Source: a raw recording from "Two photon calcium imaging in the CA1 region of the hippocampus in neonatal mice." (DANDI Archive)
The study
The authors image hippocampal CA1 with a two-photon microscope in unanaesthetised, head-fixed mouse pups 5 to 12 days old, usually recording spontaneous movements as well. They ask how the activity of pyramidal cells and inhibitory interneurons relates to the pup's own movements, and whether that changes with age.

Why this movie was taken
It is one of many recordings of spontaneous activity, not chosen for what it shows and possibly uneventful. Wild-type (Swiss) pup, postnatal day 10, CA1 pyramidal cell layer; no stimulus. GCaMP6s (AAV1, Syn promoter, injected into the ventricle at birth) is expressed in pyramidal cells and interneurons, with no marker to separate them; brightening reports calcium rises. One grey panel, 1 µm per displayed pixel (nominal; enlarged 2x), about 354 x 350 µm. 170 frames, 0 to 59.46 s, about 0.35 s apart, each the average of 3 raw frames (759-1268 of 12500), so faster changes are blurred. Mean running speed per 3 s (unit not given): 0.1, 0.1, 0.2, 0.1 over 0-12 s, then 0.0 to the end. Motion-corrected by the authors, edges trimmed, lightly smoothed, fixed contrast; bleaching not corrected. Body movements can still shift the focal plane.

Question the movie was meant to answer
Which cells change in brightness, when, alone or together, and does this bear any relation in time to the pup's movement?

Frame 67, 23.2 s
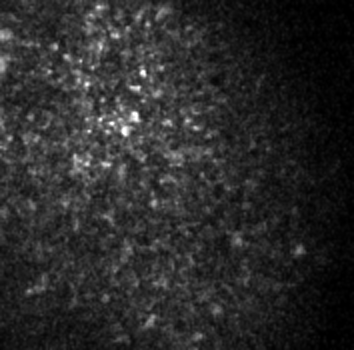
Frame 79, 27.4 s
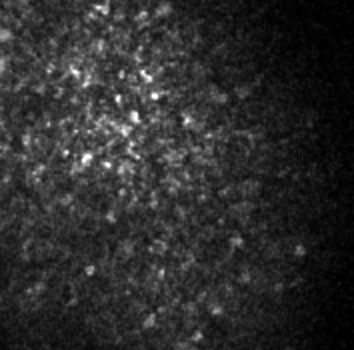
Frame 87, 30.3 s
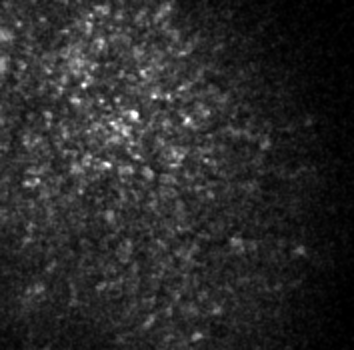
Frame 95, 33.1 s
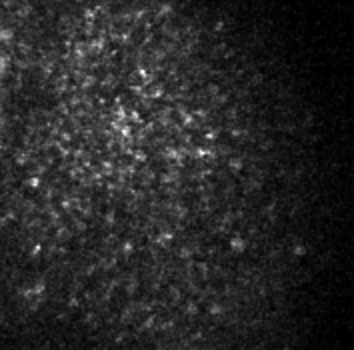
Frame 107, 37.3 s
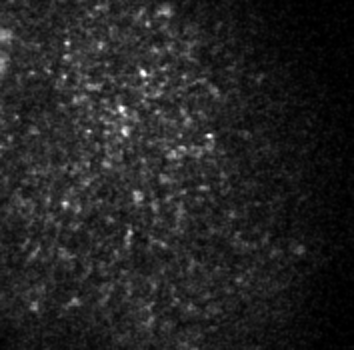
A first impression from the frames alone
The same set of separated profiles appears in both field-wide raised states. In the contact sheets these profiles recur at matching positions at about 23.6-30.3 s and 56.6-59.5 s. The lower-edge profile is not evident before the first rise or through most of the interval between the two. The notes follow only the upper member in this way. One reading is a neuronal ensemble recruited in both network events. The other is that tissue returns to the same depth each time, so part of each 'population event' is a change of section. The match is incomplete: the strong lower member of the central group fades during the first raised state but stays bright in the second, which argues against a pure repeat of one depth. The recurrence is visible; its cause is inferred.

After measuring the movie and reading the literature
Same cells partly return in two hippocampal surges
In a resting 10-day-old mouse pup, two surges of hippocampal brightness about 33 seconds apart lit up 26 of the same 364 cell-sized spots, where chance gives about 10, but the spots were not a fixed group and a shift in imaged depth could not be ruled out.

The cause is not settled: deciding between repeated neural recruitment and a repeated depth needs a z-stack or a second colour, and neither exists here. What can be shown is the recurrence itself.

A ten-day-old pup ran a little for twelve seconds and then, by the wheel record, stayed still. During that rest its CA1 field brightened twice, from about 22.5 s and again in steps at 52 and 57 s. All four profiles named by the reader are up in both surges. The lower-edge one goes from 10 to 146, down to 16, and back to 138. They belong to a larger group: 26 of 364 automatically found profiles rise both times, where about 10 are expected. This holds across thresholds, with well-spaced profiles and with local shuffling. In correlation the surge pairs exceed every other pair of times tested, though in excess count only narrowly.

It is not one set switched on twice. The upper central and lower-field profiles were already bright at 3-15 s, when the other two were dark. About half of the first surge's risers, and most of the second's, are not shared. The shared ones rise within two seconds in the first surge but over seven in the second, in an unrelated order.

The reader was right to worry about depth. Fourteen profiles dim in both surges, twice the expected number. Even the never-bright background looks more alike between surges, and between quiet spells, than across them. The tissue jolted near 44 s without recorded running. I first argued that dimming came too early for a depth change; a control showed that timing to be a product of selection, and I withdraw it. What still favours activity is that members come and go separately, while a reference cell keeps its position and size and no full-field sideways shift appears. I put repeated recruitment at about one half and depth as main cause at about 0.3. Nearly all shared risers lie where haze also rises, so contamination from the surround remains possible, though regression leaves the match intact.

In the same pup's second recording, 26 of 289 profiles are shared against 14.5 expected. In four other pups, none of 16 pairs of rises shows it. Recurrence here goes with one animal, through its circuit or its preparation.

Frame averaging cannot join events 33 s apart, but a single plane hides depth change and the one-minute excerpt supplies one event pair. The source passages read do not test recurrence. The nearest work, PMC9762703, found near-random recruitment with a few repeating motifs at P11; this adds at most one uncertain example.

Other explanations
1. Return to a similar depth as main cause (about 0.3; some contribution more likely).
For: never-bright background texture has two recurring states: raised-raised 0.59, quiet-quiet 0.71, raised-quiet 0.44-0.58 (ceilings 0.63-0.71). Corrected for reliability, raised-raised (0.68) exceeds raised-quiet (0.54-0.63) in this movie and slightly in 698 (0.60 vs 0.53-0.58), but not in other pups' movies measured; depth instability peculiar to this preparation would also explain why only this pup shows recurrence. 14 shared fallers vs 7.2. Disturbance near 44 s at rest (lag-1 correlation 0.75; Lo drops to 95).
Against: member dissociations; R in place; no lateral shift; opposite-direction changes fewer than chance (12 vs 17.8) says the pattern repeats but not why. Dim texture may itself be weak activity or neuropil.
2. Haze scaling static speckle (about 0.05). Against: partial r 0.45; surges elsewhere give no overlap. For: only 2 of 26 shared risers lie in low haze (0.66 expected), so surround contamination is not excluded.
3. Coincidence or persistently excitable cells, no ensemble (about 0.15). Against: nulls in checks. For: one event pair; count excess 13.4 vs 12.3 for the best other time pair.
4. Display, splicing, bleaching: not the cause; fixed contrast, no identical frames, E, F, C unclipped.
5. Averaging and excerpting: 3-frame averaging (0.35 s) and 0.5 px smoothing cannot link events 33 s apart, but blur onset order. One plane merges cells and neuropil across the optical depth. The authors' motion correction acts in-plane, so depth change stays in. The 60 s excerpt of about 25 min leaves one event pair and cuts the second event.

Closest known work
PMC9762703 (opened, passages read) is nearest: two-photon CA1 in head-fixed pups at P4, P11, P18. Same: significance-tested recurring activation patterns ('motifs') in the second postnatal week; few at P11 (2.5±0.9; repetition rate 16.6±5.9%), bursts recruiting cells almost at random. Different: many events over about 20 min, pyramidal GCaMP, mainly nitrous oxide, fields with excessive z-drift excluded. Left as new: only one more example, at P10 in one unanaesthetised pup, with depth unresolved.
PMC9363116 (source, opened, passages): SCEs and shift of activity to immobility; no recurrence test found.
PMC7318612 (not opened, abstract): z-motion artefacts in awake two-photon imaging, the rival.
Villette et al. 2015 (seen only as a citation inside PMC9762703): recurring patterns in adult hippocampus.

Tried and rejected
- Lateral drift: full-field 0.25 px or less with a 2 px positive control recovered; tiles mostly under 0.5 px, up to about 1 px in the weakest tiles.
- Haze and static contrast: regressed out; r stays 0.45.
- Fixed recruitment order: not found, r = 0.01.
- Dimming ROIs lead risers: withdrawn, explained by selection and window edge.
- Fallers as mirror of the field: no clear mirror, r 0.04 raw, -0.13 in contrast, 14 ROIs.
- Same cells in 698: match r 0.154 at large offset vs 0.11-0.12 for other pups, 0.88 for own halves; no usable match.
- Background texture as a clean depth test: ambiguous.
- Permutation alone as null: replaced by thresholds, spacing, local shuffles and time pairs.
- A lower threshold let 715 be tested; its rises are small and no overlap appears.
- Registration in a check failed on a library argument; replaced by a check. Automatic match for F in a check picked a neighbour; F re-measured in checks.
- Not run: z-stack, second colour, full 12,500-frame traces (not available).

